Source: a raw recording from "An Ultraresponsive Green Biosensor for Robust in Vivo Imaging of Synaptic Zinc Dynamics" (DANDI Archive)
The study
Many cortical synapses release zinc together with glutamate. The authors test whether hpGRISZ, a genetically encoded green sensor that brightens with extracellular (synaptic) zinc, can report sound-evoked zinc in living mouse auditory cortex, using two-photon imaging, and wide-field imaging before and after a zinc chelator or control infusion.

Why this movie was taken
It is one of several two-photon recordings of sound trains without drug, in different mice. Mouse GRISZ_03 (female, P67, SOM-cre) had AAV9-hSyn-hpGRISZ injected in the right auditory cortex; excitation 920 nm. Left panel: fluorescence, fixed contrast. Right panel: dF/F against each pixel's median over time, smoothed, dim pixels damped; mid-grey no change, white +18%, black -18%. Broadband sounds of 100 ms came at about 6, 13, 20, 27, 34 and 41 s, between 20 and 80 dB, order not recorded. The clip runs 0 to 49.52 s, 125 frames, about 0.4 s each (pairs of 5 Hz frames averaged). It is the mean of 10 repeats of motion-corrected movies, so single trials cannot be seen; bleaching is not corrected. Abrupt bright or dark patches or bands can be tissue movement. No reliable scale; the picture may be rotated or mirrored.

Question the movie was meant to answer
Does sensor fluorescence change around the sounds, and if so when, where and in which direction?

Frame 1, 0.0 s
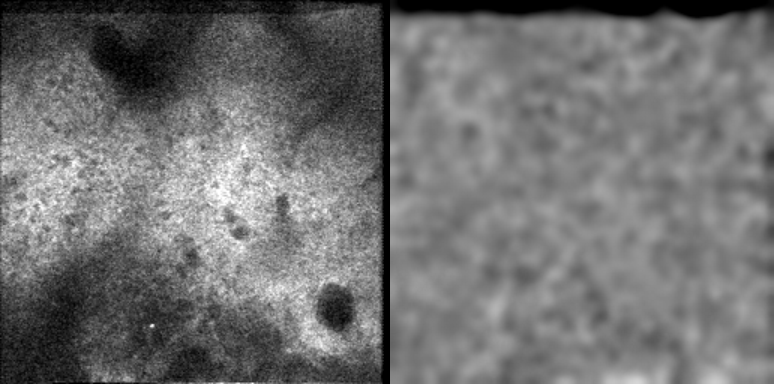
The tissue is living auditory cortex, in which neurons display the zinc sensor hpGRISZ on their outer surface. At many of its glutamatergic synapses, the transporter ZnT3 is known to load zinc into vesicles, so that firing releases zinc with glutamate into the cleft, where it can restrain NMDA receptors and tune the gain of sound responses (PMC5876454). Because the hSyn promoter drives expression in neurons generally, the sensor should sample zinc around many cell types, not only somatostatin cells.

The sensor fills the neuropil, the felt of axons, dendrites and synapses, as a fine-grained haze without resolvable single processes. Small unlabelled gaps within it are probably cell bodies or cross-cut capillaries; the large oval gap and the broad shadowed tracts are probably blood vessels, which hold no sensor and absorb light from tissue beneath them. Uneven brightness therefore reflects expression and optics as well as zinc.

The cortex is now at rest with respect to the stimulus, about 6 s before the first sound. dF/F stays near its median, with a weak mottle expected from noise and no coherent zinc signal; a black strip along one field border and a faint bright patch on the opposite border are probably registration effects. The sounds will test whether evoked release lifts the neuropil above this baseline.

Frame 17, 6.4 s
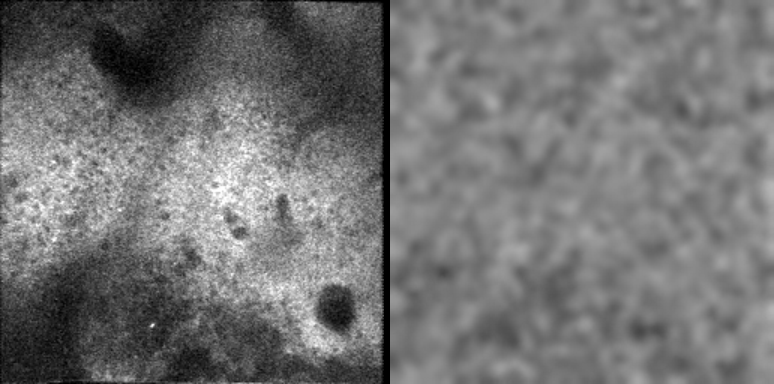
The cortex stays at its resting level through the wait and into the first moments after the first sound, due at about 6 s. At 6.4 s the neuropil shows no coherent rise in hpGRISZ signal: its mean is within about 0.1% of its level in the silent seconds before. Auditory cortex normally fires within tens of milliseconds of a sound, so vesicular zinc may already be in the clefts. The sensor may still be binding it, or the release may be too small or too sparse to exceed the noise. The sound could also have been one of the quieter ones, so this single early sample cannot rule out a response.

The vessel-shadowed tissue dips at about 1.6 s, briefly recovers near 2.8 s, and from about 3.2 s sits 1 to 2% below its median. Because the dip precedes the sound, it is not evoked; slow changes in blood volume or focus are likelier than falling zinc. The border marks seen at the start have gone, which fits a registration effect.

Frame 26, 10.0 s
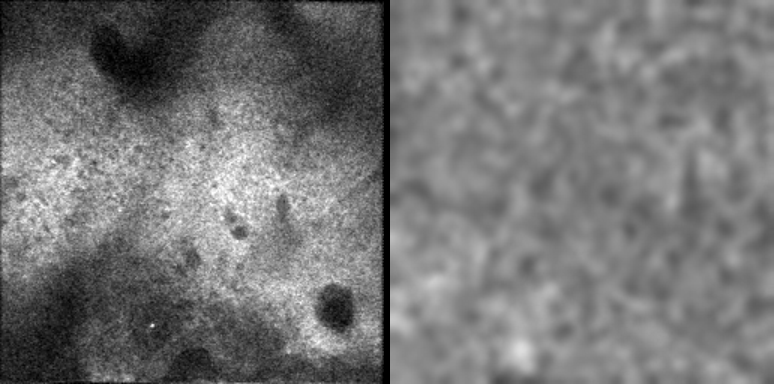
The cortex gives no clear zinc response to the first sound: for about 3 s afterwards the mean signal of the brightly labelled neuropil holds within a few tenths of a percent, with no coherent rise or decay in hpGRISZ. A slight excess at 8.8 to 9.6 s is no larger than one in the silent period. Slow binding by the sensor now looks a less likely reason for the flat sample at 6.4 s, because a delayed rise had time to appear. A quiet sound, sparse release or rapid zinc clearance remain possible.

At 10.0 s the vessel-shadowed tissue abruptly turns from about 1% below its median to 3% above it, within about 0.4 s. The well-labelled neuropil falls by about 0.8% in the same step, except at the end farthest from the large oval gap. This is probably brain movement rather than zinc: it comes about 4 s after the sound, in opposite directions in neighbouring tissue. The neuropil's fine grain blurs as it happens, as expected if the tissue shifts through the focal plane or a few of the ten repeats fall out of register.

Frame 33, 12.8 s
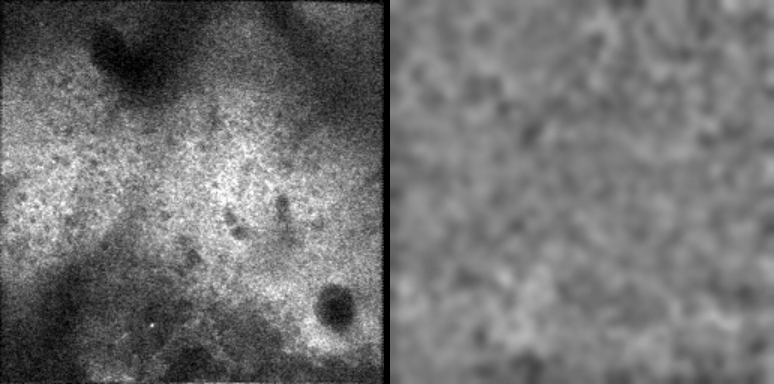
The brain stays displaced for more than 2 s and then returns quickly. The vessel-shadowed tissue holds 3 to 5% above its median from 10.4 to 12.4 s, then drops to about 2% by 12.8 s, leaving a weak, patchy excess. Brain movement remains the best explanation. While the patches are strongest, a dark band runs along the adjacent field border and the two side borders briefly change in opposite directions, as expected when displaced tissue is realigned. The small unlabelled gaps stay in place, but the neuropil's fine grain remains softened until 12.4 s and partly recovers at 12.8 s, so a small depth change or misaligned repeats probably accompany the sideways displacement.

A change in blood volume could also alter how much light the vessels absorb, and its seconds-long course would be plausible, but it would not explain the border bands. Zinc release is unlikely: the well-labelled neuropil, where the sensor samples most synapses, lies about 1% below its level before the shift while the shadowed tissue is bright. The cortex therefore approaches the second sound, due at about 13 s, not fully settled and still without a clear evoked zinc signal.

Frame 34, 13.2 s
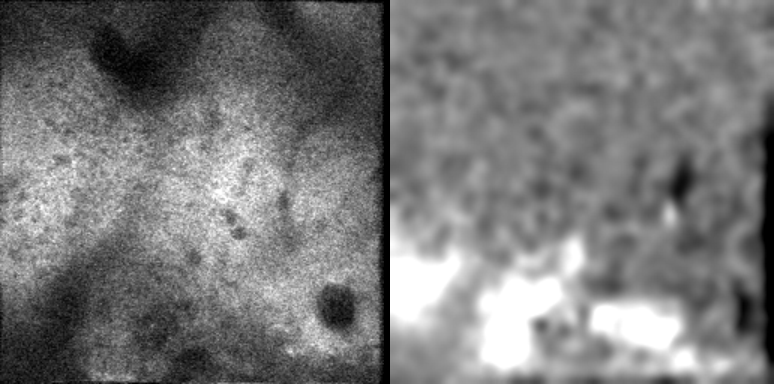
The brain most likely jolts just as the second sound arrives, a movement rather than a zinc response. Within about 0.4 s the vessel-shadowed tissue rises from about 2% above its median to some 17% on average, with saturated patches, while one side border turns sharply dark. An unlabelled gap in the neuropil gains a paired dark and bright flank, the mark of a displaced structure. A bright fleck in the shadowed tissue loses half its peak and the neuropil's fine grain smooths, as if some repeats are misaligned. Sensor-filled tissue has probably moved into places normally shaded by vessels.

The timing suggests a startle or postural twitch. Sounds are known to evoke small, stereotyped body movements in head-fixed mice (PMC9905016), and this sound may have been louder than the first. The similar shift at 10.0 s came without a sound, however, so coincidence is possible. Vessel dilation usually develops more slowly and would not explain the displaced gap. The well-labelled neuropil moves in opposite directions across the field, down by nearly 3% toward the oval gap and up by about 1 to 2% at the far end. No broad zinc rise is evident, though motion could mask a small one.

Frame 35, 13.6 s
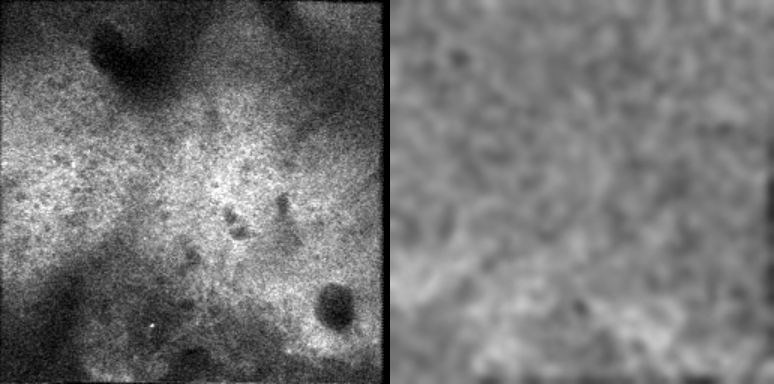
The brain springs back almost as fast as it jolted, but not completely. Within 0.4 s the saturated patches in the vessel-shadowed tissue collapse from about 17% to an uneven excess of about 4%, the paired dark and bright flank beside the displaced gap disappears, and the dark side border fades. The small unlabelled gaps look crisp again and the bright fleck recovers, but the neuropil's fine grain is only partly restored, so some repeats are probably still out of register. Recovery this quick strengthens the case for a brief twitch, since vessel dilation normally takes seconds to reverse. The shift at 10.0 s, held for more than 2 s, suggests a sustained posture, or movements at different times across repeats.

The remaining excess is about twice that at 12.8 s, so it probably includes incomplete resettling as well as what was left from before the sound. With motion now small, about 0.6 s after the second sound, the well-labelled neuropil lies near its median. Any evoked zinc signal is therefore absent, delayed or lost in the residual movement.

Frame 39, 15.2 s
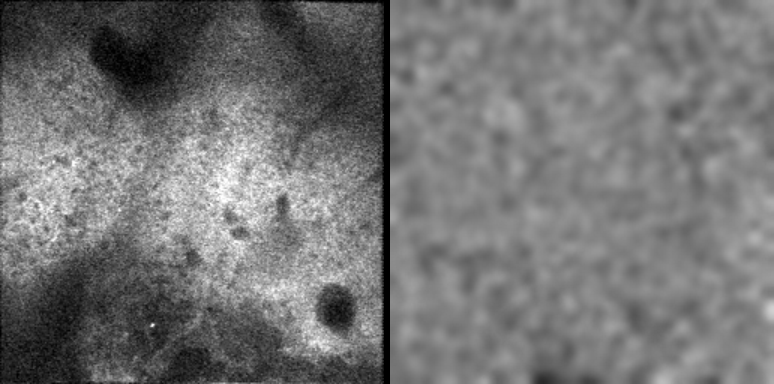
The brain moves once more and then settles, with no zinc response emerging behind it. At 14.0 s the excess strengthens again where well-labelled neuropil meets vessel-shadowed tissue, a side border turns dark, and the large oval gap, probably a vessel, gains a dark rim along part of its edge. These signs together fit a small shift of tissue and vessel. The excess fades through 14.4 s and is nearly gone by 14.8 s, so the spring-back I described at 13.6 s was only partial. The mouse probably made a second, weaker movement or a postural adjustment, or the twitch had different timing across repeats.

By 15.2 s, about 2 s after the second sound, the cortex is close to its median almost throughout, apart from small spots at the borders. With motion largely gone, the neuropil shows no lingering hpGRISZ rise. A small or rapidly cleared zinc release remains possible, since motion could have masked it earlier.

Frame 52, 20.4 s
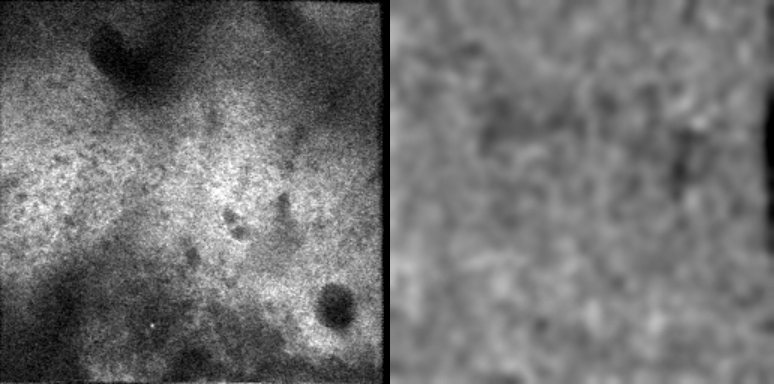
The brain probably shifts again around the third sound, due at about 20 s, after staying still for most of the interval. From 16.0 to 20.0 s the mean signal of the neuropil varies by no more than about 0.4%, so the second sound left no delayed hpGRISZ rise or dip, and this quiet stretch is a fair baseline.

By 20.4 s the well-labelled neuropil has fallen by about 1.2% in a single step, most clearly beside one vessel shadow and toward the oval gap, while the end farthest from that gap is unchanged. Tissue around the opposite shadow brightens faintly. Opposite changes like these fit shadows and labelled tissue sliding together. A thin dark streak also appears along the faint vessel-like tract above the elongated gap, one side border turns black, the bright fleck in the shadow dims and the fine grain softens. Falling zinc would not explain the border band or the fleck, and blood-volume changes usually develop more slowly.

A second movement close to a sound makes a sound-triggered twitch more plausible, although a small dark spot was already at that border before the sound. No coherent zinc rise is visible, but motion could hide one.

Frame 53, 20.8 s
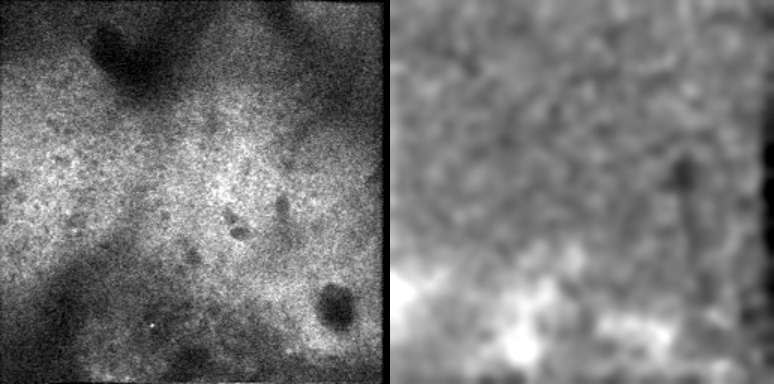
The brain's movement around the third sound grows and changes form, still without a recognisable zinc response. Within 0.4 s, the faint brightening in the vessel-shadowed tissue becomes saturated patches along the margin of the labelled neuropil, and its mean rises from about 2 to nearly 10% above median. The thin dark streak now runs farther along the faint vessel-like tract and the side border stays black, so vessels and labelled tissue are probably still displaced.

The patches return to much the same tissue as at 10.0 and 13.2 s, which suggests that the brain shifts along a similar path each time and exposes the same shadow margins. They are still growing up to about 0.8 s after the sound, late for a startle reflex; a slower postural movement, or movements at varied times across repeats, would fit better. The well-labelled neuropil sinks further, to about 1.3% below its median, mostly in the half nearer the oval gap. That is the opposite of a zinc rise and argues against widespread release, though displacement could hide a small local one.

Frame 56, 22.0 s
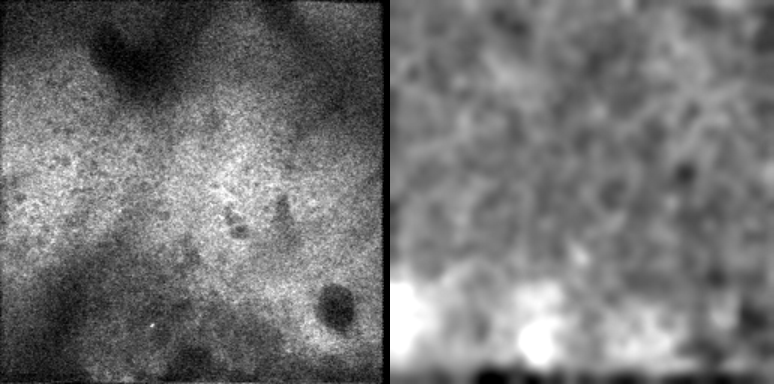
The brain stays displaced almost 2 s after the third sound, so this looks more like a sustained postural movement than a brief startle. The bright patches in the vessel-shadowed tissue spread and merge instead of fading. The field borders darken in turn: the side band weakens, returns at 21.6 s and is mostly gone by 22.0 s, as a band along the adjacent border deepens. The direction of displacement is therefore probably changing, or differs among repeats.

The gaps suggest movement in depth too. The two small ones become paler and less separate, the elongated one lengthens into a taper, and the large oval one, probably a vessel, gains a bright and dark pair and a brighter interior without changing size. The focal plane may now cut these structures at a slightly different level.

The well-labelled neuropil has sunk to nearly 1.8% below its median: it falls 2 to 3% across the middle and toward the oval gap but not at the far end. Shifts in depth of several micrometres are known to change fluorescence in behaving mice (PMC7318612). Falling zinc or more blood overhead could also dim tissue, but neither explains the altered gaps, and a dilating vessel would be expected to darken inside. A broad zinc rise remains unsupported.

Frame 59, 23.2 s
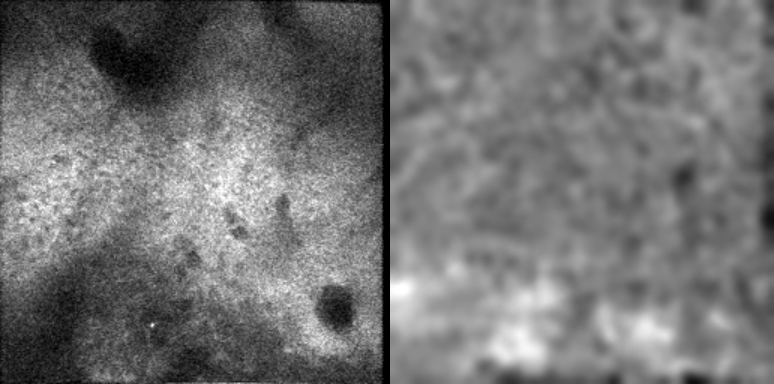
The brain starts to settle about 3 s after the third sound, but it is not yet back in place. The saturated patches in the vessel-shadowed tissue shrink from 22.4 s and fade unevenly, and by 23.2 s they are weaker but still clear, with the tissue nearly 8% above its median. The dark band along the adjacent border deepens briefly at 22.4 s and then thins, while the side border darkens again, so some displacement probably remains in another direction. The small unlabelled gaps separate again, and the elongated one loses some of its taper, as expected if the focal plane is returning to its usual level.

This return is slower than the spring-back at 13.6 s. The mouse may be relaxing a held posture, or the repeats may be realigning at different times. A slow blood-volume change could contribute to the fading patches, but not to the border bands. The well-labelled neuropil climbs from about 1.8% below its median at 22.4 s to about 1% below at 23.2 s. This is recovery of the earlier dimming in step with the tissue's return, so it should not be read as a delayed zinc rise.

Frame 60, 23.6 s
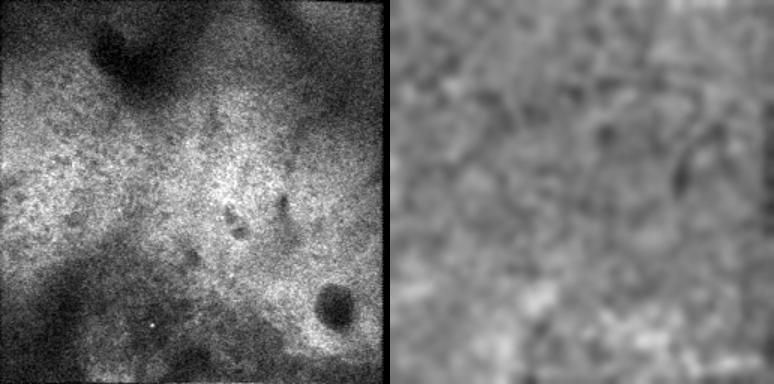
The brain takes its largest step back within 0.4 s, though the return is not complete. In the vessel-shadowed tissue the mean excess drops from nearly 8 to just over 4% and the saturated patches break into a faint, uneven excess. The dark band along the adjacent border disappears and the side-border band weakens. The oval gap and the small unlabelled gaps regain crisp edges, as expected if tissue is returning to its usual place and depth. Blood volume would be unlikely to recover this abruptly, or to change the borders at the same time.

Thin dark streaks still lie beside the elongated gap and across the neuropil toward the opposite vessel shadow, probably where narrow vessels or processes remain slightly offset.

About 3.6 s after the third sound, the well-labelled neuropil is still about 0.6% below its median, but rising as the tissue resettles. No lasting, widespread zinc rise above the earlier baseline is uncovered, although a brief one could have passed while the tissue was displaced.

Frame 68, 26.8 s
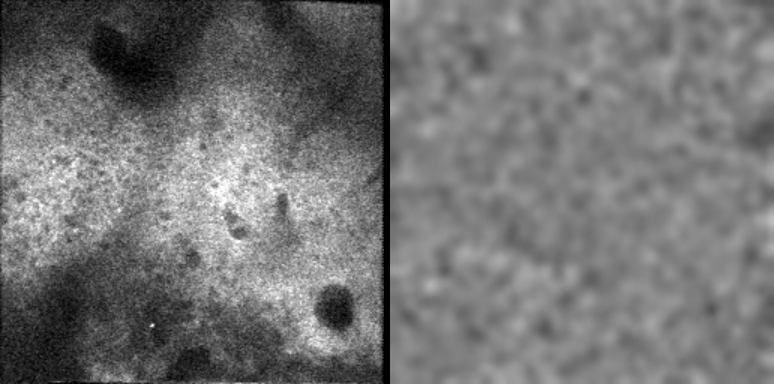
The brain finishes resettling and the cortex returns to rest before the fourth sound, due at about 27 s. The last recovery is gradual: at 24.0 s a patchy excess remains in the vessel-shadowed tissue and a short dark edge appears on the large oval gap, so that probable vessel is still slightly offset. By 24.8 s the edge is gone and the excess is faint, and by 26.4 s little but mottle is left. Dark spots at the side border persist until about 25.6 s, so a small misalignment, perhaps in only some repeats, outlasts the main return.

The well-labelled neuropil creeps up from about 0.4% below its median at 24.0 s to its pre-sound level by 26.8 s, in step with the return of its fine grain. The slow tail therefore fits resettling tissue, with blood volume a possible contributor, and no hpGRISZ rise above the earlier baseline appears from about 4 to 7 s after the third sound. Any zinc released was cleared, hidden by the earlier movement or too little to detect. With the tissue back in register, the fourth sound meets a cleaner baseline than the second did.

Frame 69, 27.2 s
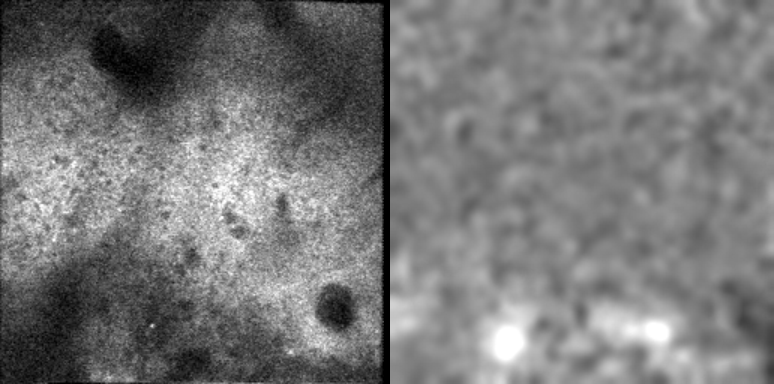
The brain most likely moves again as the fourth sound arrives, with no broad zinc response alongside it. Within 0.4 s of a nearly flat baseline, the vessel-shadowed tissue gains two compact, saturated patches joined to weaker excess, and the side border beyond the large oval gap darkens. The small paired gaps and the elongated gap turn paler and less distinct, and a bright fleck in the shadowed tissue dims, which suggests that the focal plane has shifted slightly too.

Zinc release near active synapses could in principle be this local, but it would not alter the gaps or darken the border. Three of the four sounds have now coincided with a shift, so a sound-triggered twitch is more likely than chance, although the shift at 10.0 s shows that the mouse also moves without a sound. The well-labelled neuropil stays near its median, only about 0.2 s after the sound, so a slower or small hpGRISZ rise remains possible.

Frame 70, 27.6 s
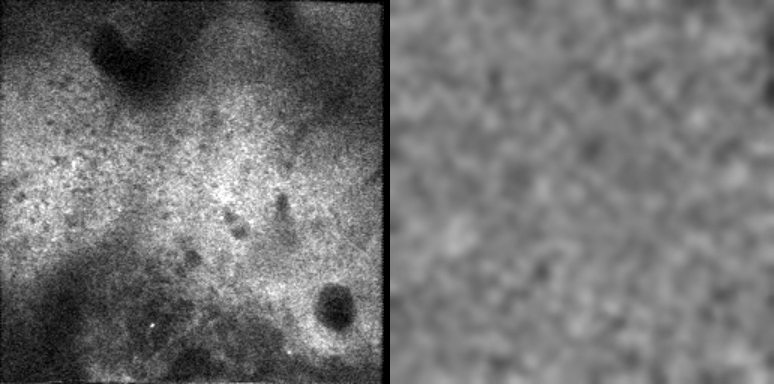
The brain snaps back into place within 0.4 s, more completely than after the second sound, so this movement was brief. Both saturated patches in the vessel-shadowed tissue vanish, the paired and elongated gaps darken and sharpen, and the bright fleck recovers, as expected if tissue returns to its usual position and depth. Only a small dark spot remains at the side border, now farther from the oval gap, so a slight offset may persist in some repeats.

So short a shift fits a startle-like twitch better than the held displacement after the third sound, and vessel dilation would not normally reverse this fast. With motion nearly gone about 0.6 s after the fourth sound, the well-labelled neuropil shows only mottle around its median. A large, widespread zinc rise lasting this long is therefore unlikely, although a small, local or slower one could still be missed.

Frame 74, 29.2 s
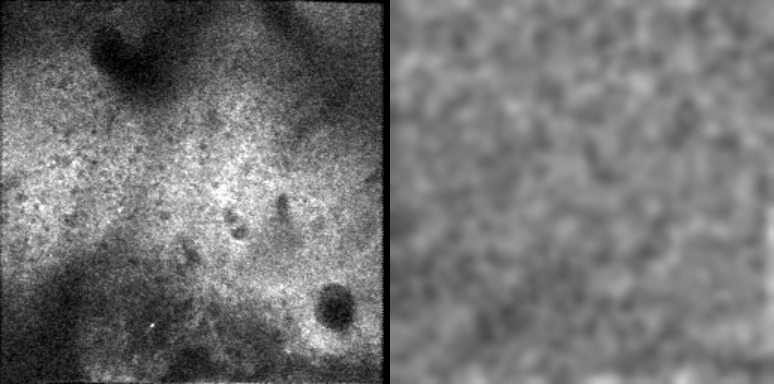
The cortex stays quiet for about 2 s after the fourth sound, so the brief twitch uncovers no delayed zinc response. The brain remains in place: the dark spot at the side border is gone by 28.0 s, and the paired, elongated and oval gaps keep their positions and edges. The well-labelled neuropil shows only mottle that changes from frame to frame, so with little motion to mask it, a broad, lasting hpGRISZ rise is unlikely.

By 28.8 to 29.2 s the vessel-shadowed tissue sits faintly and patchily below its median. Sound-evoked blood flow could do this, because more blood absorbs more light and the delay of about 2 s is plausible. A similar dip preceded the first sound, however, so it may simply be this tissue's resting level, read against a median raised by the repeated shifts. A thin bright strip at the side border at 29.2 s probably marks a slight new misalignment.

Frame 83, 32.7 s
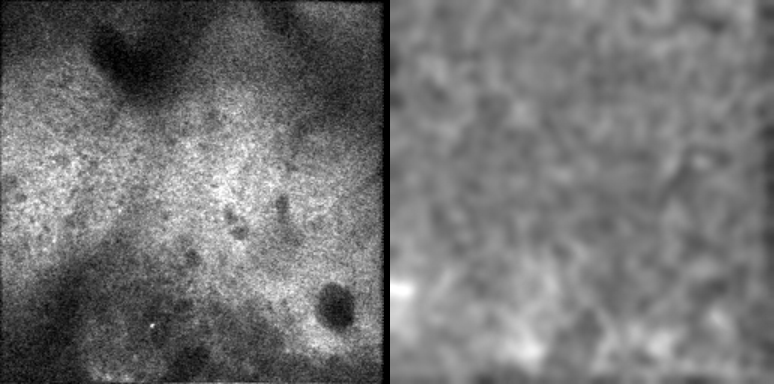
The brain shifts again more than a second before the fifth sound, due at about 34 s, so a sound did not trigger this movement. Like the shift at 10.0 s, it shows that the mouse also moves spontaneously, although the regular intervals could conceivably let it anticipate.

Until 32.3 s the cortex is quiet: the mean signal of the well-labelled neuropil stays within about 0.3% of its median to more than 5 s after the fourth sound, with no late hpGRISZ rise. The faint dip in the vessel-shadowed tissue stays weak and patchy rather than growing, so it lends little support to a blood-flow response.

By 32.7 s that tissue brightens in patches to about 5% above its median, most strongly at the side border away from the large oval gap, while the opposite border darkens. The neuropil falls by about 0.9% in the same step, except at the end farthest from the oval gap. Its grain softens, the paired gaps pale and the elongated gap regains its taper, as after the third sound, which suggests sideways displacement with a small depth change. A neuropil fall with this pattern before a sound shows that movement alone can accompany such dimming, and zinc release would not reshape the gaps. The fifth sound may therefore meet an already displaced baseline.

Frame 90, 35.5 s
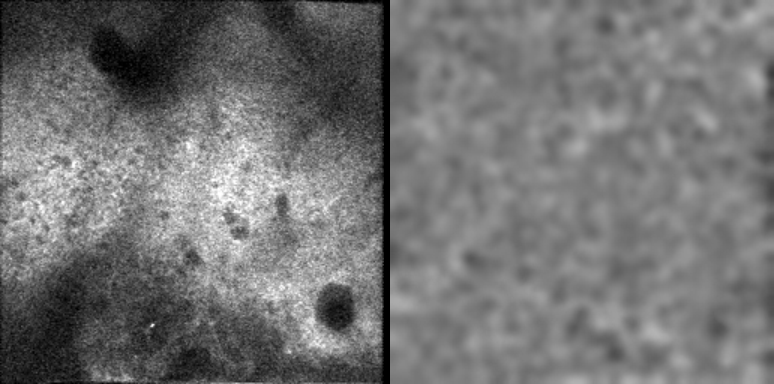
The brain is still displaced when the fifth sound arrives at about 34 s, then settles within roughly 1.5 s, with no zinc response emerging. Before the sound, the bright patch at the side border weakens by 33.5 s while another strengthens in the vessel-shadowed tissue and the adjacent border darkens, so the direction of the shift is probably changing or differs among repeats.

At 34.3 s the excess spreads more diffusely through the shadowed tissue, the side border beyond the oval gap turns black in spots, and a dark spot appears near the faint vessel-like tract. A small sound-triggered twitch may have added to the movement already under way, but the two cannot be separated. The excess falls from about 6 to 4% at 34.7 s, holds at 35.1 s and then drops to under 1% by 35.5 s, apart from a dark side border.

The well-labelled neuropil lies about 0.8 to 1.3% below its median from 33.1 to 34.3 s and is back at it by 35.5 s, as the fine grain sharpens. This fall began before the sound and ends with the movement, so it gives no evidence of a zinc change. As the motion subsides, no lasting, broad hpGRISZ rise is left, though the unsettled baseline makes this a weaker test than the fourth sound.

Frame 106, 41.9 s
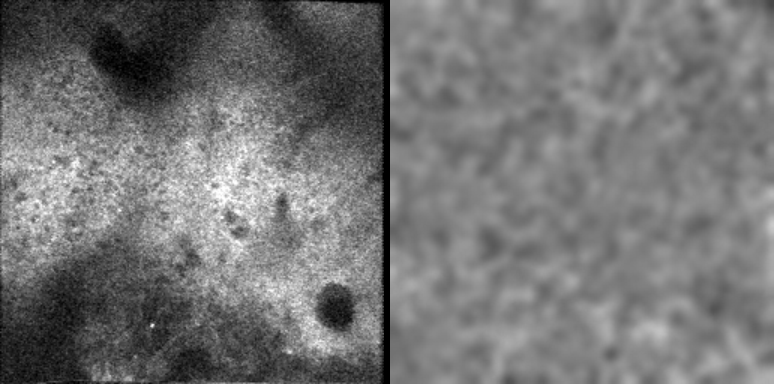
The cortex stays quiet and in place from the fifth sound's aftermath to about 1 s after the sixth, due at about 41 s. The mean signal of the well-labelled neuropil stays within about 0.3% of its median, and from 41.1 to 41.9 s it changes by no more than about 0.2%, within its ordinary scatter. A compact bright spot in the neuropil at 36.7 s is gone by the next frame. Local zinc release could look like this, but a lone spot of about 6%, more than 2 s after a sound, is no brighter than the strongest grains of mottle at other times.

The gaps keep their positions and edges. Only a weak excess, at most about 2%, appears in the shadowed tissue at 40.3 s, before the sound, and again at 41.9 s, so no jolt like those at the second, third and fourth sounds follows this one. The sound may have been too quiet to startle the mouse, or the mouse may have habituated.

The steady neuropil from about 1.5 to 6 s after the fifth sound also argues against a large delayed zinc signal, and shows little bleaching over this interval.

